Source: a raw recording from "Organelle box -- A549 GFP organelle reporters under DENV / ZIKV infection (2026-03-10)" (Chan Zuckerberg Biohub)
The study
Live A549 human lung adenocarcinoma cells, each well carrying one GFP-tagged organelle marker, were imaged in 3D every 6 h on a spinning-disk confocal in two uninfected wells, one Dengue-infected well and one Zika-infected well.

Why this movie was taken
It is one field of an uninfected control (well A5), a baseline for infected wells with the same marker; 61 fields were filmed with this marker (29 uninfected, 16 Dengue, 16 Zika). Nobody chose it for what it shows, and it may be uneventful. Left: GFP-tagged G3BP1, a marker for stress granules, as a maximum projection that may not span the cells' whole depth; gamma 0.7, fixed contrast, and the brightest parts can saturate. Right: label-free phase reconstructed from brightfield, one plane. No nuclear or membrane channel is shown. Only 4 frames, at 0, 6, 12 and 18 h after the first; cells can move, divide or detach unseen between them. Scale 0.353 µm per pixel. No correction for bleaching, drift or focus was added. Fields of one well may overlap and are not independent replicates.

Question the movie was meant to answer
Without virus, how is the G3BP1 signal distributed within the cells, and do it, cell shape or cell number change over 18 h?

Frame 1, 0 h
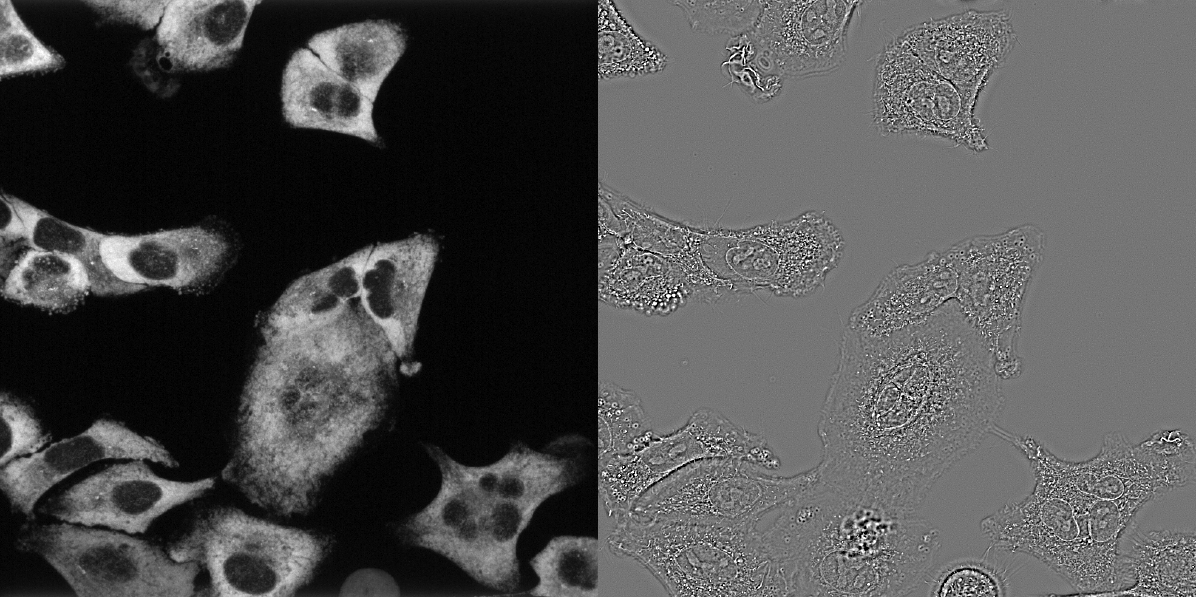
These are A549 lung adenocarcinoma cells, an epithelial line, spread singly and in small islands with bare substrate between them. G3BP1 is an RNA-binding protein that is mostly dispersed in the cytoplasm of unstressed cells. In other work, when stress stalls translation initiation and mRNA runs off polysomes, the freed RNA drives G3BP1 to condense into stress granules. Dengue and Zika viruses can interfere with that response, so this uninfected well asks what G3BP1 and the cells do over 18 h without virus.

At this moment the cells look largely unstressed: GFP-G3BP1 fills the cytoplasm as a fine haze and is depleted from the nuclei, with no field of large, bright granules. A few small puncta lie near nuclei and along thin cell margins; they could be small condensates, vesicles or membrane protrusions, and one marker cannot decide. Brightness varies between neighbours, probably through differences in expression and cell thickness.

The population is mixed. Several cells have lobed or multiple nuclei, common in a cancer line: one star-shaped cell at lower right holds three nuclei, outlined in phase, and one very large, flat cell has overlapping nuclear outlines in phase but little G3BP1 depletion there, perhaps because cytoplasm above adds signal in the projection. A faint, smoothly rounded cell at the field's edge is probably in mitosis: its G3BP1 fills the visible part with no nucleus-shaped gap, and fine retraction fibres radiate from it in phase. The edge cuts it off, so a loosely attached cell is not excluded.

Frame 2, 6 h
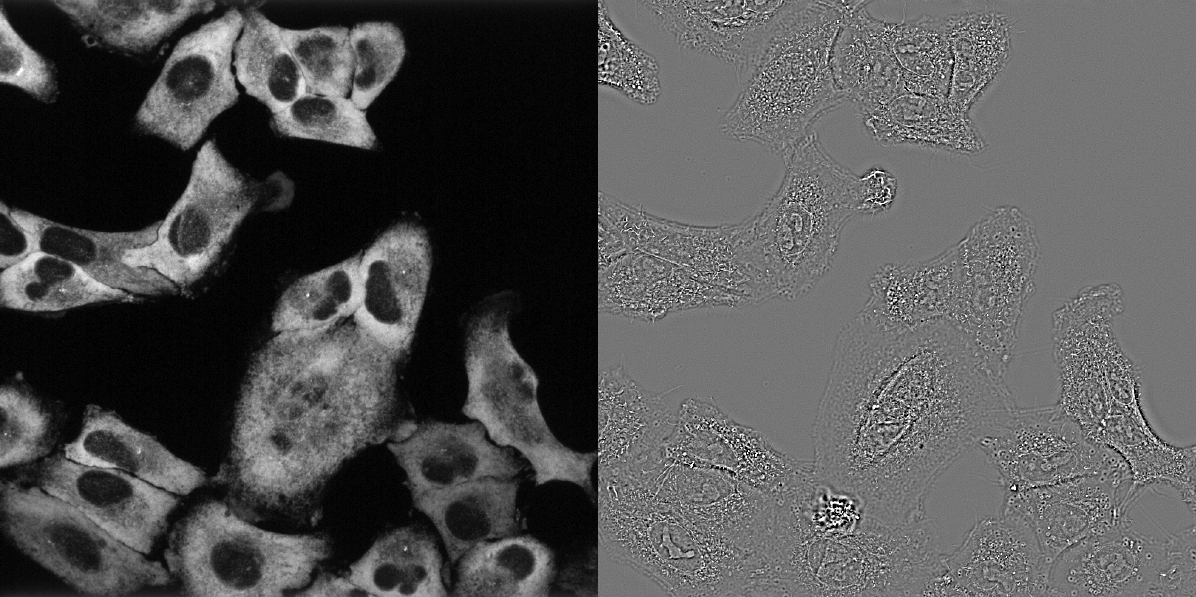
The uninfected cells are migrating, spreading and probably dividing, while G3BP1 stays dispersed: the cytoplasmic haze persists, nuclei remain depleted, and only scattered puncta lie beside some nuclei. No widespread stress-granule response is visible at 6 h.

The cell at the end of the left-hand chain has turned its long axis and extended toward the upper island, probably by remodelling actin and its adhesions. Its neighbour, compact with a bright rim at 0 h, has flattened, exposing a two-lobed nucleus. The marginal dots sit outside the main cell bodies, which fits membrane protrusions or retraction fibres better than stress granules.

The trinucleate cell at lower right has very probably not divided but crawled: an elongated cell with a thin leading lamella now lies about 40 µm further up, and phase still outlines three nuclei in it. Separate cells fill the space it left. Two of them are faint and adjoin each other; they could be daughters of the rounded, probably mitotic cell, which is gone from the lower edge, or migrants from outside the field.

Where the upper island had two cells, four now adjoin each other, with another beside them. Division is likely, but migration could contribute. The giant cell has hardly moved.

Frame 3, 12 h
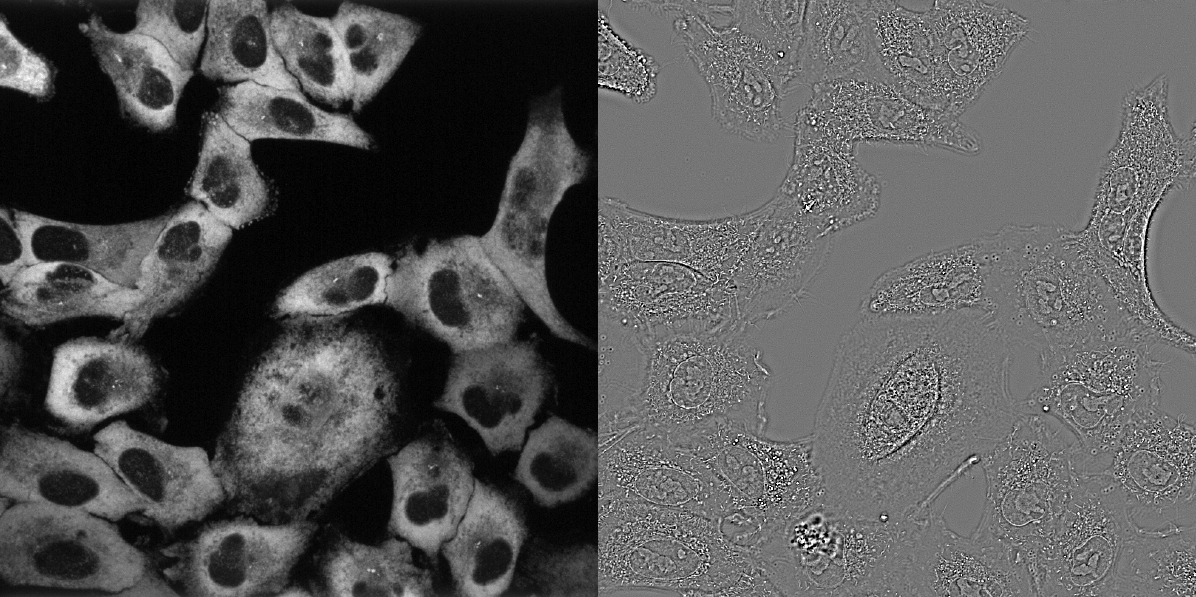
The cells continue to migrate and remodel their contacts without a visible stress-granule response: G3BP1 stays diffuse in the cytoplasm and largely excluded from nuclei. The two cells above the giant cell each keep a small punctum beside the nucleus, at times rod-shaped, and several other cells have similar ones. That pattern is unlike a field of stress granules and might reflect a pericentrosomal structure or a vesicle, which this marker cannot identify.

The trinucleate cell has carried its nuclei roughly 65 µm further up since 6 h, so it has moved bodily rather than only stretched, trailing a long tail. The right-hand cell of the pair has spread and shifted sideways to meet it. Adhesion turnover and actin-driven protrusion probably power this. The chain at left now joins the upper island through two cells where one stood at 6 h; division or migration could explain the extra cell. Dots fringing its free margin again suggest retraction fibres. Below the chain, a compact cell with a bright rim occupies formerly empty ground, probably the cell that was cut by the field's edge at 6 h.

The giant cell stays put, but its G3BP1 haze thins along its upper and lower periphery while the middle holds its brightness. A few small round gaps in the haze are probably vacuoles. Phase shows the thin margin extending beyond the bright cytoplasm, so the dim rim is not simply lost area.

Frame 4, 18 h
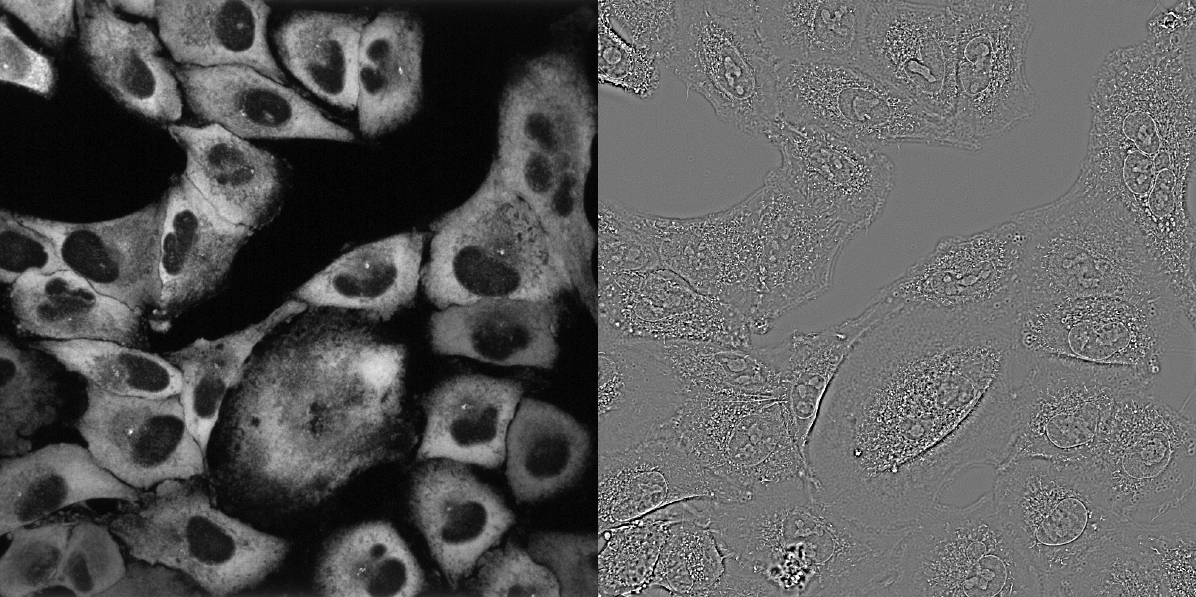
The uninfected cells end the series still without a visible stress-granule response: G3BP1 remains cytoplasmic and mostly excluded from nuclei, while cells spread into remaining gaps. The pair above the giant cell again shows small perinuclear puncta, as do many other cells, so these look like a common feature of this line rather than a growing granule response. In the right-hand cell of the pair, dark elongated gaps now cross the haze, probably organelles that exclude G3BP1.

The trinucleate cell has slowed, moving its nuclei only about 20 µm, and has broadened against that cell, its three nuclei still together. A slender cell now runs along the giant cell's left margin to touch the pair, probably by actin-driven protrusion. Near the lower-left corner, two compact, adjoining cells replace one larger cell, suggesting recent division, although its mitosis was not captured. Cells look more numerous and crowded, but migration prevents a firm count of divisions.

The bead-fringed cell in the left chain now has a broad, thin edge with few dots, which fits retraction fibres giving way to a spreading lamella. The giant cell gains one broad, bright G3BP1 patch where the haze was thin at 12 h, at one end of a granule-rich core that has lengthened in phase. The patch is probably thicker or redistributed cytoplasm; its diffuse texture argues against stress granules.

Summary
G3BP1 is an RNA-binding protein that stays dispersed in unstressed cytoplasm and condenses into stress granules when stalled translation releases mRNA (PMC10824102). In these uninfected A549 cells it remained a cytoplasmic haze, depleted from nuclei, at 0, 6, 12 and 18 h. Small puncta were present but did not become more numerous or develop into a field of large granules. Dengue- and Zika-infected fields filmed the same way did gain many compact bright granules by 12 to 18 h, so such a response would have been visible here. This fits cells without a strong stress response, although translation was not measured and a transient response between frames would be missed.

The cells changed more than their G3BP1 pattern did. At 0 h they formed small islands with wide gaps. By 6 h the upper island held more cells and the left chain had reached toward it; by 12 h they touched. A trinucleate cell crawled more than 100 µm up the right side over 18 h, recognisable by its three nuclei. By 18 h a slender cell bordered the giant cell and much of the lower field was crowded. Actin-driven protrusion and adhesion turnover probably drove the spreading, and division probably added cells: one rounded cell at 0 h was probably mitotic, but no division was followed through. The giant cell stayed in place while its G3BP1 became uneven.

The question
The movie answers partly. All four frames show G3BP1 mainly in the cytoplasm, low in nuclei, with sparse puncta and no widespread granule response. Its overall distribution is stable; the clearest exception is the giant cell, whose periphery thins by 12 h and which has a bright patch and dim periphery at 18 h. Cell shape changes throughout as cells spread, elongate and form contacts. The area covered by G3BP1-containing cells rises from about 36% to 63% of the field. Cell number rises, by eye, from about 20 to just over 30 including cut-off edge cells, but migration prevents a division rate. One field with 6 h gaps cannot represent the whole control or exclude brief stress granules.

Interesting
1. The giant cell's G3BP1 becomes concentrated inward, with a bright patch at 18 h at one end of a lengthened granular core, while phase still shows a broad thin margin. Overlapping nuclear outlines in phase suggest it is multinucleate; it could also be senescent, with thickened or reorganised central cytoplasm. The redistribution is fairly clear, its cause uncertain. DNA content, senescence markers, and z-stacks with an inert cytoplasmic marker would separate these.

2. Small perinuclear puncta, some rod-shaped, recur in many cells and also in other uninfected fields. They could be pericentrosomal assemblies, vesicles or small condensates; I am confident that they are common, not that each is the same object between frames. Test with pericentrin, lysosome and P-body markers, frequent imaging, and cycloheximide, which should dissolve stress granules.

3. In phase, a dense, granular cluster stays with a lower cell in all frames, shifting as that cell region moves. It could be engulfed debris, a vacuole cluster or material stuck on top. Persistence is likely, location unknown. Membrane and lysosome dyes in 3D would show whether it is internal.

